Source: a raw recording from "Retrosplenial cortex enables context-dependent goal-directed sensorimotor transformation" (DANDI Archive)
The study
Thirsty head-fixed mice learn to lick for water within 1 s of a brief single-whisker deflection, but only while one of two background noises plays (alternating every 20 trials); licking after a tone is always rewarded. The collection was made to ask how context changes the flow of cortical activity from sensation to movement.

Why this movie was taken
It is one recording of many, not chosen for what it shows. Awake mouse RD045, left dorsal cortex, widefield through the cleared skull; no single cells resolved. Marker: GCaMP6f in layer 2/3 excitatory neurons (line inferred); brighter means more population calcium, but blood volume also alters brightness. One dF/F panel, each pixel's 25th percentile subtracted, -1.9% (black) to +3.4% (white), no haemodynamic correction. 15 raw frames averaged per frame (0.15 s); 0-29.85 s. Anterior right, lateral up, midline at bottom; top right corner is outside the brain and can flicker. Pink noise (whisker rewarded). Whisker deflections: 2.9 s (first lick ~3.4 s, water), 20.9 s (~21.3 s, water); no-stimulus trial: 10.5 s (~11.5 s, no water). Other movements unlisted. Approximate sites (x from left, y from top, %): whisker S1 (36,42), whisker S2 (34,26), tongue/jaw S1 (61,41), tongue/jaw M1 (74,52), anterolateral motor (80,66), whisker M1/M2 (70,81), retrosplenial (43,90).

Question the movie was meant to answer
Does cortical brightness change around the whisker, no-stimulus and lick events, and if so where and when?

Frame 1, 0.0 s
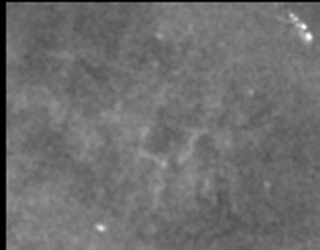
Layer 2/3 excitatory neurons across the left dorsal cortex form a network linking touch to action. GCaMP6f reports their pooled calcium, so each point sums the cell bodies, dendrites and axons of many neurons. From other work, a whisker deflection excites the brainstem and then the thalamus, which drives whisker S1. S1 cells pass the signal to whisker S2 and whisker M1/M2, and anterolateral motor and tongue/jaw areas help turn it into licking. Here pink noise tells the mouse that a deflection pays, so the experiment asks whether that sensory signal spreads into lick-related areas, and how this differs from a trial without a stimulus.

Now, 2.9 s before the first deflection, the cortex is quiet on this scale. Whisker S1 and S2 stay close to their surroundings, and the tongue/jaw and anterolateral motor areas show no focal rise. Posterior and medial cortex, toward retrosplenial, is only slightly brighter than frontal cortex, which could be ongoing spontaneous activity or blood volume. The thin branching lines medial to the sensory areas follow the shape of surface vessels. They probably reflect a difference in vessel diameter or blood content from baseline, or slight brain movement, rather than neuronal firing, a warning that small slow changes here need not be calcium.

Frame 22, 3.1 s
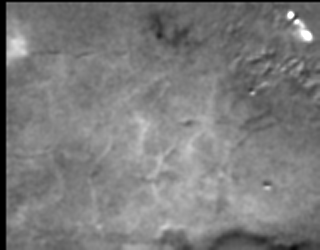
The cortex moves from shifting spontaneous activity into a broader active state around the deflection, but no clear whisker response shows and the brain is also shifting. A patch posterior and medial to whisker S1 brightens at 1.1-1.5 s, whisker S2 flashes at 1.8 s, and at 2.7 s the posterior patch returns with a second one on the anteromedial edge of S1. All precede the deflection, so they are probably ongoing network activity, perhaps linked to self-generated whisking or posture.

From 2.9 to 3.1 s the patch beside S1 fades instead of growing, so any S1 response was too small to stand out; another recording from this mouse shows that S1 can rise by about 0.9% within 0.2 s of a deflection. A small rise between whisker S2 and auditory cortex starts in the frame containing the deflection, and could be touch, sound or spontaneous activity.

By 3.1 s, before the first lick, medial frontal cortex around whisker M1/M2 is diffusely brighter by about 0.8%. Sensory drive or lick preparation could contribute, but displacement, faint anterolaterally at 2.7 s, strengthens in this same frame, and a GFP mouse with no calcium sensor shows a 0.3-0.6% frontal rise at the same stage of its trials. The bright posterior-lateral spot could be neighbouring cortex or tissue shift; I would not assign it.

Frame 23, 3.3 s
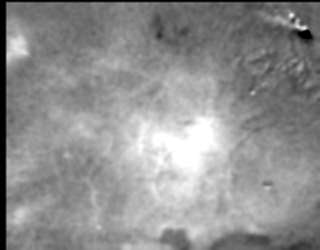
Neurons in the sensorimotor cortex between whisker S1 and the motor areas fire strongly together just before, or right at, the first lick (~3.4 s). Within about 0.15 s, a patch anteromedial to whisker S1 and medial to tongue/jaw S1 goes from near its surroundings to beyond the top of the dF/F scale. This is too fast and large for blood volume, and tissue shift would give paired light-dark edges rather than a filled patch, so calcium is the likely source.

The location best fits forelimb and hindlimb cortex. Probably the mouse is moving its paws or bracing as it starts to lick, so the cells carry limb commands, sensory feedback, or both; no limb is tracked here to test this. Weaker brightening spreads around the patch, into nearby whisker S1 and toward tongue/jaw S1, while tongue/jaw M1 and anterolateral motor cortex show no comparable peak. The strongest response so far is therefore not in the mapped whisker or licking sites.

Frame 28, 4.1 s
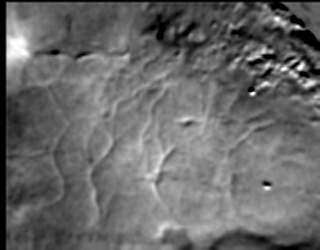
The sensorimotor neurons between whisker S1 and motor cortex end their burst as licking gets under way. The posterior part of the patch drops out first, by about 3.6 s, while the anterolateral part, medial to tongue/jaw S1, stays near the top of the scale to 3.8 s. That part is still well above its surroundings at 3.9 s, then falls to nearly their level by 4.1-4.2 s. Such a fast loss fits GCaMP6f decaying after most firing stops, so the burst probably accompanied the start of a movement rather than sustained drinking. Published forelimb and hindlimb S1 coordinates (PMC10097678), scaled to the sites mapped here, fall in the middle of the patch and at its posterior edge. The order could mean hindlimb activity ended before forelimb activity, but that is a guess.

Paired light-dark vessel edges appear abruptly at 3.8 s and persist, so the brain has shifted and stayed displaced, probably as the mouse licks or changes posture. The steepest loss comes just after that step, while the displacement is steady, so displacement alone cannot explain it. Tongue/jaw M1 and anterolateral motor cortex still show no clear focal peak, though motion could mask a weak one. The posterior-lateral spot strengthens with the shift, favouring a displacement contribution there.

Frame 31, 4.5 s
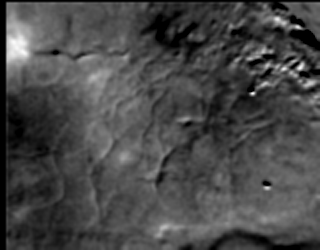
The cortex is leaving its active state, probably through two overlapping processes: calcium falls as firing subsides, and blood volume rises in response to the earlier activity. Between 4.1 and 4.5 s, brightness drops steadily across sensorimotor and posterior cortex. The vessel between whisker S1 and the motor areas, and its branch toward tongue/jaw S1, go from bright-edged to dark. Sharp displacement marks nearby barely change, so further brain shift is unlikely to be the main cause. In other work, arterioles begin dilating within about a second of local firing, and the added haemoglobin absorbs light; this darkening comes about 1 s after the burst. It is therefore not good evidence of inhibition.

Two small areas resist the decline: one medial to whisker S1 stays bright, and one beside whisker S2 brightens slightly by 4.5 s. These may be local activity linked to ongoing movement. Licking sites still show no focal peak, though haemodynamic dimming could hide a modest calcium rise.

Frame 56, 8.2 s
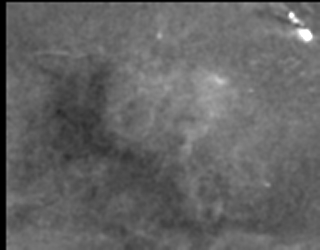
Vessels over tongue/jaw S1 widen and then recover, so the blood response inferred at 4.5 s now has stronger support. Branching vessels darken sharply by 5.1 s, spread by 5.7 s and mostly fade by 7.0 s. The deepest point comes about 2 s after the first lick, as expected when dilated arterioles bring in light-absorbing haemoglobin, and a GFP mouse with no calcium sensor also shows dark sensorimotor vessels about 2 s after a rewarded lick. This probably hid some calcium, so the lack of a focal rise over tongue/jaw S1 is weak evidence against licking activity. Darkness then lingers medially, as a diffuse patch over limb cortex at 7.2-7.7 s.

Between those vessels, sensorimotor cortex medial to whisker S1 brightens again at 5.1 s and fades by 5.7 s, with a weaker return further forward at 6.0 s, probably more limb or posture movement. The posterior-lateral spot vanishes by 5.4 s, as the displacement reverses, supporting displacement as its cause.

As the brain settles, cortex posterior to whisker S1, likely visual or parietal, flashes at 7.0 s and has faded 0.3 s later, fast enough to suggest a brief spontaneous burst; by 8.2 s it is dark. Tongue/jaw S1 is then modestly brighter, from calcium or from blood volume falling below baseline.

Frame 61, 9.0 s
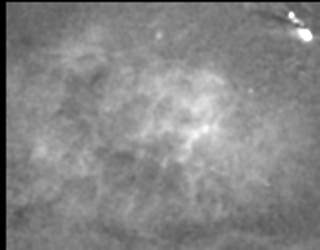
Posterior cortex swings from a brief quiet spell back to activity, while sensorimotor cortex keeps rising, with no listed stimulus or lick. Cortex just behind whisker S1, probably visual or parietal, dims further to 8.4 s, ending sharply along the S1 border, then brightens markedly by 8.6 s. A change this fast fits many neurons resuming firing together better than blood volume. The far posterior and medial parts recover first; the strip beside S1 stays dim until about 8.9 s. That order could be a travelling spontaneous wave or areas recovering at different times.

Tongue/jaw S1 and the cortex medial to it brighten more gradually, peaking at 9.0 s. The vessel branches there, dark at 5.1 s, are now bright, so blood volume has probably dropped below baseline, supporting the second option at 8.2 s. The tissue between them brightens too, so calcium may also rise, perhaps with an unlisted movement. This unsettled state is the starting point for the no-stimulus trial at 10.5 s.

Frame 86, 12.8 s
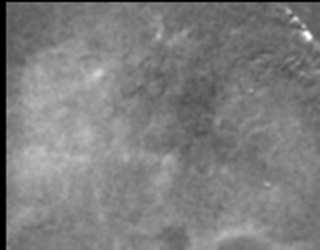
Limb-region sensorimotor neurons fire in repeated bursts without a whisker deflection, so this site's burst at 3.3 s need not be a touch response. By 9.6 s the tissue around tongue/jaw S1 has faded while thin vessels stay bright, suggesting that calcium fell while blood volume stayed low. At 10.2 s the area medial to tongue/jaw S1 exceeds the scale in two foci, before the no-stimulus trial. It declines straight through the start of that trial at 10.5 s. It then jumps again at 11.3-11.4 s, just before the unrewarded lick at about 11.5 s, as it did before the rewarded lick at 3.4 s. The filled focus favours calcium, although displacement begins with it. Paw or posture movement around licking probably drives these bursts.

At 12.2 s the patch is intense and most of the cortex, including medial frontal areas, brightens. This may be movement-related arousal, but strong vessel displacement means part could be optical. By 12.8 s the displacement has reversed, and tongue/jaw S1 and nearby sensorimotor cortex are dim, probably from falling calcium and incoming blood, while posterior cortex stays brighter. A compact patch at the posterior edge of whisker S2 peaks at 12.5 s and is fading; S2 flashed at nearly the same site at 1.8 s with no displacement, so local firing is likelier than an optical effect.

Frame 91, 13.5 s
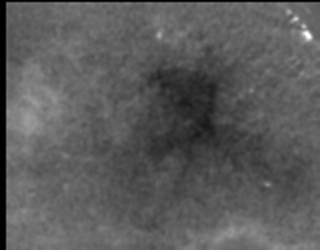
Two processes now diverge: blood probably keeps entering the sensorimotor cortex that was just active, while posterior neurons hold a brief burst and then mostly stop. Over tongue/jaw S1 and the limb region medial to it, darkening deepens from 12.9 s, and by 13.2 s branching vessels stand out, one reaching toward whisker S1. This comes about 1 s after the 12.2 s burst, the same lag as after the first lick, supporting arteriole dilation driven by local activity. By 13.5 s the branches are less distinct while the tissue stays dark and weaker dimming extends toward medial motor cortex. Falling calcium probably adds to this, so it is not clear evidence of inhibition.

Behind whisker S1, activity in probable visual cortex contracts into a compact patch by 13.1-13.2 s, then mostly collapses between 13.3 and 13.5 s, fast enough to suggest calcium decaying after synchronous firing stops. With no listed event, spontaneous or movement-linked activity is likeliest. The patch at the posterior edge of whisker S2 disappears by 13.1 s while the small remaining displacement hardly changes, which again favours S2 neurons falling silent over an optical origin.

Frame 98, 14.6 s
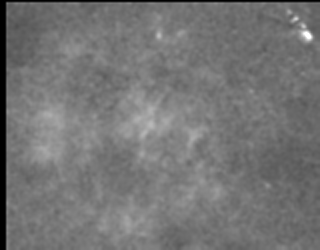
The sensorimotor cortex is clearing its blood response while neurons in several separate areas become active together, with no listed stimulus or lick. Tongue/jaw S1 and the limb region stay dark to 13.7 s, then recover until little darkening remains at 14.3 s, about 2 s after the large burst. By 14.6 s a vessel fork medial to tongue/jaw S1 is brighter than its surroundings, suggesting that blood volume there is falling below baseline.

From 14.1 s, patches beside whisker S1 on its anteromedial side and just behind whisker M1/M2 brighten, joined by 14.3 s by one near retrosplenial cortex. Their compact shape and speed favour calcium, though the vessel-like streak beside S1 shows some blood contribution. In other work S1 and M1 excite each other, so this is probably spontaneous or movement-linked co-activation. Posterior activity also resumes: a small far-posterior patch glows at 13.7 s and dips, then a broader one closer to S1 rises from 14.1 s, peaks at 14.4 s and is still bright at 14.6 s. Residual displacement also settles.

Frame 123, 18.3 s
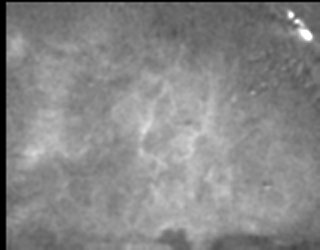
The cortex twice enters a broad, probably movement-linked active state without a listed event, with a focal limb burst between them. At 15.6-15.8 s a band from tongue/jaw S1 through limb cortex to near whisker M1/M2 brightens while posterior cortex dims. Vessel edges and the dark midline show displacement, and the far posterior-lateral spot returns with it, so part may be optical. At 16.1-16.2 s, with displacement nearly gone, limb cortex medial to tongue/jaw S1 lights up as a compact, filled focus, more than 1% above the cortical average. Its neurons are the likely source, and they fall quiet by about 16.5 s.

Activity then shifts posteriorly and laterally: by 16.5 s neurons behind whisker S1 and S2, including probable auditory cortex, are brighter. At 17.1 s tongue/jaw S1 and limb cortex darken, about 1 s after the focal burst. The vessel medial to whisker S1 stays bright, so dilation is not uniform; falling calcium probably contributes alongside local blood inflow. From 17.7 to 18.2 s, a compact patch in probable visual cortex and a weaker one in auditory cortex suggest two groups firing together. At 18.3 s brightening spreads over sensorimotor and medial frontal cortex as displacement returns, and both patches lose definition. The cortex is thus still unsettled 2.6 s before the next deflection.

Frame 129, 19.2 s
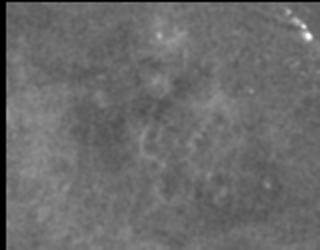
Two groups of sensorimotor neurons outlast the broad active state, then fall quiet in sequence. By 18.5 s, one focus stands out medial to whisker S1 and another medial to tongue/jaw S1. Both persist at 18.8 s, when the midline and vessel displacement marks have largely gone, so calcium explains them better than tissue shift. The posterior focus fades by 18.9 s while the anterior one stays strong, then most of that is lost by 19.1 s. This resembles the order after the 3.3 s burst and fits a movement ending. The anterior focus lies close to published forelimb coordinates (PMC10097678), but the posterior one lies on the anteromedial edge of whisker S1, about 1 mm lateral to the hindlimb site, so it may be whisker or trunk cortex rather than hindlimb.

By 19.2 s whisker S1 is slightly dark, but nearby vessels remain faintly bright, so falling calcium probably outweighs blood inflow so far. Posterior cortex regains modest brightness. A small patch lateral to tongue/jaw S1 outlasts the displacement and may be local activity, though its point-like centre is hard to interpret. The cortex is settling 1.7 s before the deflection.

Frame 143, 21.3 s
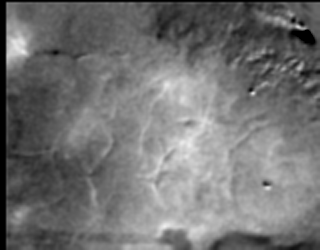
The sensorimotor cortex, already slowly activating, gives its best candidate whisker response so far, then joins a broad state around the lick. The settling at 19.2 s did not last: neurons behind whisker S2, probably auditory cortex, became active from 20.0 to 20.6 s, and tongue/jaw S1 rose to a compact peak at 20.7 s, both before the deflection.

As tongue/jaw S1 fades, brightness appears beside it, toward whisker S1, in the frame containing the deflection. At 21.0 s, about 0.1 s after the deflection, it forms a compact focus anterolateral to the whisker S1 marker, with a band reaching back to S1 and hardly any displacement. This fits thalamic input driving S1: it is one of the sharpest local rises at S1 in this recording (0.4-0.6% over 0.3 s), and a deflection in another recording from this mouse brightened the same strip more strongly. Neighbouring tissue was already active, so one trial cannot settle it.

By 21.3 s, around the first lick, brightening spans limb cortex, tongue/jaw S1 and frontal areas including whisker M1/M2, while posterior and auditory cortex darken. Movement-related firing and sensory drive probably contribute. However, strong vessel and midline displacement starts at 21.2 s and the posterior-lateral spot returns with it. A GFP mouse also brightens by 0.3-0.6% over frontal cortex at this stage, so part of the rise is probably optical.

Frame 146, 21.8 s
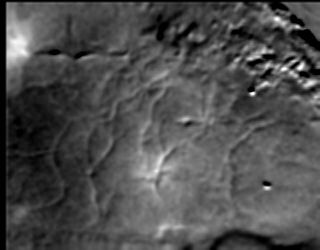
Brightness across tongue/jaw S1, limb cortex and frontal cortex comes down from the shared active state within about 0.5 s, just as licking for water should be under way. Tongue/jaw S1, limb and medial frontal cortex fall together and most of the rise is gone by 21.8 s. Blood inflow, which came about 1 s after earlier bursts, is probably too slow to explain most of this. Falling calcium and brain shift remain, and they cannot be separated here: displacement grows throughout the fall, and a GFP mouse with no calcium sensor loses up to about 1% over the same areas within 0.3 s of lick onset as its brain shifts. So the width of this decline is weak evidence that neurons stop firing.

One focus medial to whisker S1, close to published hindlimb coordinates (PMC10097678), stays bright through 21.8 s. It follows a vessel fork that also brightened during the 3.9 s shift, but its filled glow suggests some calcium. Here the anterolateral part stops first, the reverse of 3.3 and 18.5 s, so the order I proposed is not fixed.

The patch behind whisker S1 also fades and posterior cortex darkens further. Because this deepens with the displacement, it need not mean that posterior neurons fall silent.

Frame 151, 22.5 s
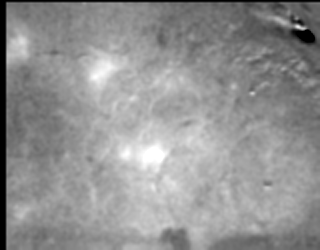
Neurons in several separate areas start a new burst about 1.5 s after the deflection, too late for a first whisker response. The earlier focus medial to whisker S1 fades by 22.2 s while posterior cortex begins recovering from its dark state. At 22.4 s, a small patch medial to whisker S1 and a broader one medial to tongue/jaw S1 brighten. By 22.5 s a stronger focus lies between them, near published hindlimb coordinates (PMC10097678), and brightness has risen across nearly the whole cortex.

Cells at the posterior edge of whisker S2 build up more gradually, from a faint rise at 22.1 s to a compact patch. Nearly the same site lit up at 1.8 and 12.5 s, so it is a recurring active spot. Whisking, self-touch or, if it borders auditory cortex, sound could drive it.

Displacement eases in steps between 22.2 and 22.5 s, so the mouse probably changes posture, and some of the global rise and posterior recovery may be optical. The S2 build-up began while displacement was steady, and the patches are filled and compact, which favours calcium, whereas the posterior-lateral spot shrinks as the shift eases. Limb and S2 cells can thus burst well after the first lick.

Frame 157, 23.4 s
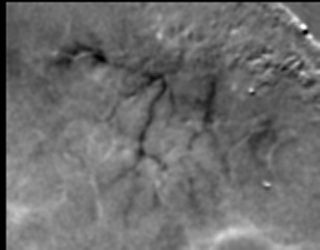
Limb-region neurons reach the peak of their burst, wind down over about half a second, and are followed by a strong blood response. The focus medial to whisker S1 grows through 22.6 s, and a second group of cells joins just anteromedial to it. The glow then spreads into surrounding cortex at 22.8 s. The compact focus is lost by 23.0 s, but diffuse brightness there stays about 1% above the cortical average and fades only by 23.4 s, so firing or residual calcium outlasts the peak. This probably accompanied a brief movement rather than sustained drinking.

Short vessel segments darken at the burst site by 22.8-22.9 s. The branching trunk lateral to it and a vessel over tongue/jaw S1 follow at 23.1 s and deepen to 23.4 s, about 1 s after the burst began. Displacement flips abruptly at 23.1 s, but then changes little while the vessels keep darkening, which favours dilation. In other work, dilation travels upstream along arterioles and pial arteries, reaching its maximum 1.3-2 s after a brief stimulus in awake mice (PMC7481125). The order here fits that, though the shift blurs it.

The whisker S2 patch fades by 22.9 s and stands out again at 23.1 s while its own brightness keeps falling, so the second appearance is probably not a new burst.

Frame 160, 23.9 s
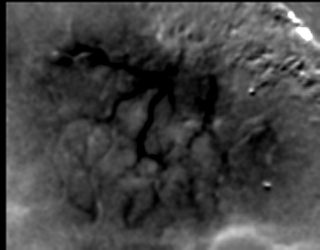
Blood now dominates the signal: arterioles feeding the sensorimotor cortex dilate strongly, and added haemoglobin probably hides much of the underlying calcium. Between 23.4 and 23.9 s, the trunk lateral to whisker S1 and its branches darken and broaden to the bottom of the dF/F scale, so some of the apparent widening is clipping. Displacement marks barely change, which confirms dilation rather than brain shift. The tree's lateral origin fits middle cerebral artery branches.

The response also recruits finer vessels, first faintly at 23.6 s, then clearly by 23.9 s in limb and medial cortex toward retrosplenial. Tissue between them dims less, while far posterior cortex and the anterolateral edge change least. Upstream and fine vessels deepen together here, so this interval does not test the upstream spread suggested at 23.4 s. The wide extent, beyond the burst site, probably reflects summed activity since 21 s, perhaps with arousal-driven dilation. A darkened branch crosses whisker S1, so its dimming is not evidence of inhibition.

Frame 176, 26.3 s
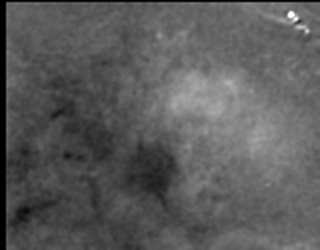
The blood response passes its peak and clears from lateral to medial, while neurons around the licking areas may become active again. The lateral trunk stays darkest to 24.3 s, but the medial branches near the midline deepen later, by 24.3-24.6 s, as the trunk begins to narrow. This order runs against the upstream spread I favoured at 23.4 s, although clipping hides exact peaks.

At 25.1 s the medial limb cortex, at and beyond the burst site, turns diffusely dark, swallowing its vessel outlines, and the darkness contracts abruptly by 25.4 s. Blood filling capillaries and draining veins probably contributes, but so rapid a swing suggests that calcium also fell and recovered. Two dark areas remain: a core in medial limb cortex, and a second patch behind whisker S1, in probable visual or parietal cortex, which appears by 25.1 s and stays dark to 26.0 s. By 26.3 s both are lifting. The posterior patch outlasts most of the vessel tree, so capillary or venous blood, or quiet neurons there, are possible causes.

Frontal cortex around anterolateral motor cortex and tongue/jaw M1, dark at 24.3 s, brightens modestly from 25.5 s, and tongue/jaw S1 follows by 26.3 s. The smooth glow, without bright vessels, allows for calcium, but blood volume falling below baseline is equally possible. Displacement has largely settled, so brain shift is an unlikely cause.

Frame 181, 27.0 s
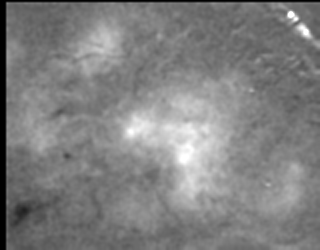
Limb-region sensorimotor neurons fire a new burst as the last of the blood response clears, with no listed stimulus or lick. The dark remnant in medial limb cortex lightens gradually from 26.3 to 26.9 s, as expected if blood volume is returning toward baseline. At its anterior edge, medial to tongue/jaw S1, a small group of cells becomes faintly active by 26.4 s. A second focus appears medial to whisker S1 at 26.9 s, and by 27.0 s both intensify sharply and a bright band joins them. That jump is too fast for blood, so calcium is likely, probably with a paw or posture movement. The anterior focus lies near published forelimb coordinates (PMC10097678); the posterior one borders whisker S1. The former dark site between them stays comparatively dim, either inactive or still masked by blood.

Cells lateral to whisker S2, perhaps auditory cortex, brighten weakly at 26.4 s, then strongly at 27.0 s along with posterior and medial frontal patches. New vessel edges show displacement then, so part of this wider rise may be optical. Tongue/jaw S1 climbs slowly and smoothly to about 1.9% by 26.9 s without jumping at 27.0 s, so slow blood recovery may explain it as well as calcium. The glow near tongue/jaw M1 loses contrast as its surroundings rise.

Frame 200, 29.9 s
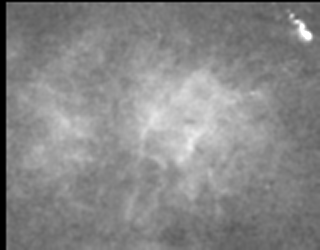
Limb-region neurons reach the widest activation of this recording, end their burst in sequence, and activity then stands out in posterior cortex before sensorimotor cortex rises again. At 27.2 s the two foci and the band between them exceed the scale, and brightness averages 1.7% across the cortex, including posterior and medial frontal areas. Midline and vessel edges show some displacement then, so part of the spread may be optical, but the filled foci favour calcium. The focus medial to whisker S1 is lost by 27.4 s while the one medial to tongue/jaw S1 stays strong, then fades by 27.9 s. A group of cells posteromedial to whisker S1, probably visual or parietal, grows from a small spot into a compact patch at 27.5-28.1 s, then spreads more diffusely by 28.5 s. Its filled shape favours calcium.

Medial sensorimotor cortex is then diffusely dark, but without the dark vessel tree seen at 23.9 s. Falling calcium, perhaps with capillary blood, explains this better than arteriole dilation, so even a wide burst need not be followed by visible dilation about 1 s later. Instead, vessels brighten from 28.9 s and stand out by 29.4 s, suggesting blood volume below baseline. By 29.9 s the tissue between them glows too, including tongue/jaw S1, as at 9.0 s, so calcium may be rising. With no listed event, such rises around licks cannot be assigned to the whisker or licking from this recording alone.

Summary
Excitatory neurons across sensory, limb and motor cortex fire in brief, shared bursts, and local blood vessels answer more slowly. GCaMP6f brightness mixes both, plus brain displacement. The cortex starts quiet (0.0 s). At 3.3 s, just before the first lick, neurons between whisker S1 and motor cortex, probably limb cortex, burst; the burst is nearly gone by 4.1 s. Vessels over tongue/jaw S1 then darken (5.1-5.7 s) and recover. Similar bursts occur around the no-stimulus trial (10.2, 11.3 and 12.2 s) and without a listed event (16.2, 18.5 s). After the second deflection, a focus appears near whisker S1 (21.0 s), followed by a widespread rise around the lick (21.3 s). Another burst at 22.4-22.8 s precedes the strongest vessel darkening (23.9 s); the last darkness, medial and behind whisker S1, lifts after 26 s. The widest activation comes at 27.2 s, again with no listed event. Posterior cortex often follows its own course, and by 29.9 s tongue/jaw S1 and nearby vessels are bright.

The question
Partly. Brightness changes around all these events, but the causes are not separable. The first deflection gives no visible S1 focus: the patch beside S1 was there before it and faded. The second gives a compact focus anterolateral to the S1 marker (21.0 s), one of the sharpest local rises there, and a same-mouse recording responds over the same strip, so a whisker response is probable but not proven. Probable limb cortex jumps just before the first rewarded lick (3.3 s) and the unrewarded lick (11.3 s), and around the lick at 21.3 s. Near each lick, medial frontal cortex brightens diffusely as displacement begins or grows. A GFP mouse, with no calcium sensor, shows a 0.3-0.6% frontal rise at the same stage and can then lose about 1%, and activity-independent controls in a related task also rose in midline and frontal regions (PMC8285666). The frontal signal here is therefore probably only partly calcium, whereas the compact limb burst at 3.3 s is several times larger than the control. Tongue/jaw M1 and anterolateral motor cortex show no reliable focal peak around licks. No burst follows the no-stimulus trial's start at 10.5 s until shortly before the lick, but unlisted periods (10.2, 16.2, 22.5, 27.2 s) contain similar bursts. One recording in one noise context cannot test the context effect.

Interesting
1. A focus medial to tongue/jaw S1 bursts repeatedly (3.3, 10.2, 11.3, 16.2, 18.5, 27.2 s) close to published forelimb S1 coordinates (PMC10097678). More posterior foci differ in place: those at 21.8 and 22.5 s lie near the hindlimb coordinates, those at 18.5 and 27.0 s about 1 mm lateral, at the edge of whisker S1. The posterior part often ends first, but not at 21.3-21.8 s. Confidence is fairly high for calcium, moderate for forelimb, low for the rest. Paw tracking and limb-stimulation maps would test it. A compact patch at the posterior edge of whisker S2 also recurs (1.8, 12.5, 22.5 s), at one site whatever the displacement, so it is probably local firing.

2. Vessels darken about 1 s after some bursts (4.5-5.1, 13.2, 23.1-23.9 s), but not visibly after the 27.2 s activation, the widest of all. Dilation may depend on how long activity lasts, on drinking or on arousal as well as local firing. I am fairly sure of the dilation, unsure of the rule. Calcium-independent reflectance imaging with pupil tracking would test it.

3. Posterior cortex sometimes darkens while sensorimotor cortex is active (15.8, 21.3 s), then recovers (22.2-22.5 s). This could be a movement-linked shift between networks, slow blood changes, or displacement, which was present both times and eased as brightness recovered. Posterior cortex also darkens with almost no displacement (8.2-8.4, 25.1-26.0 s), so displacement is not the only cause. Confidence is low. Motion and haemodynamic correction, and correlation with movement over many trials, would test it.

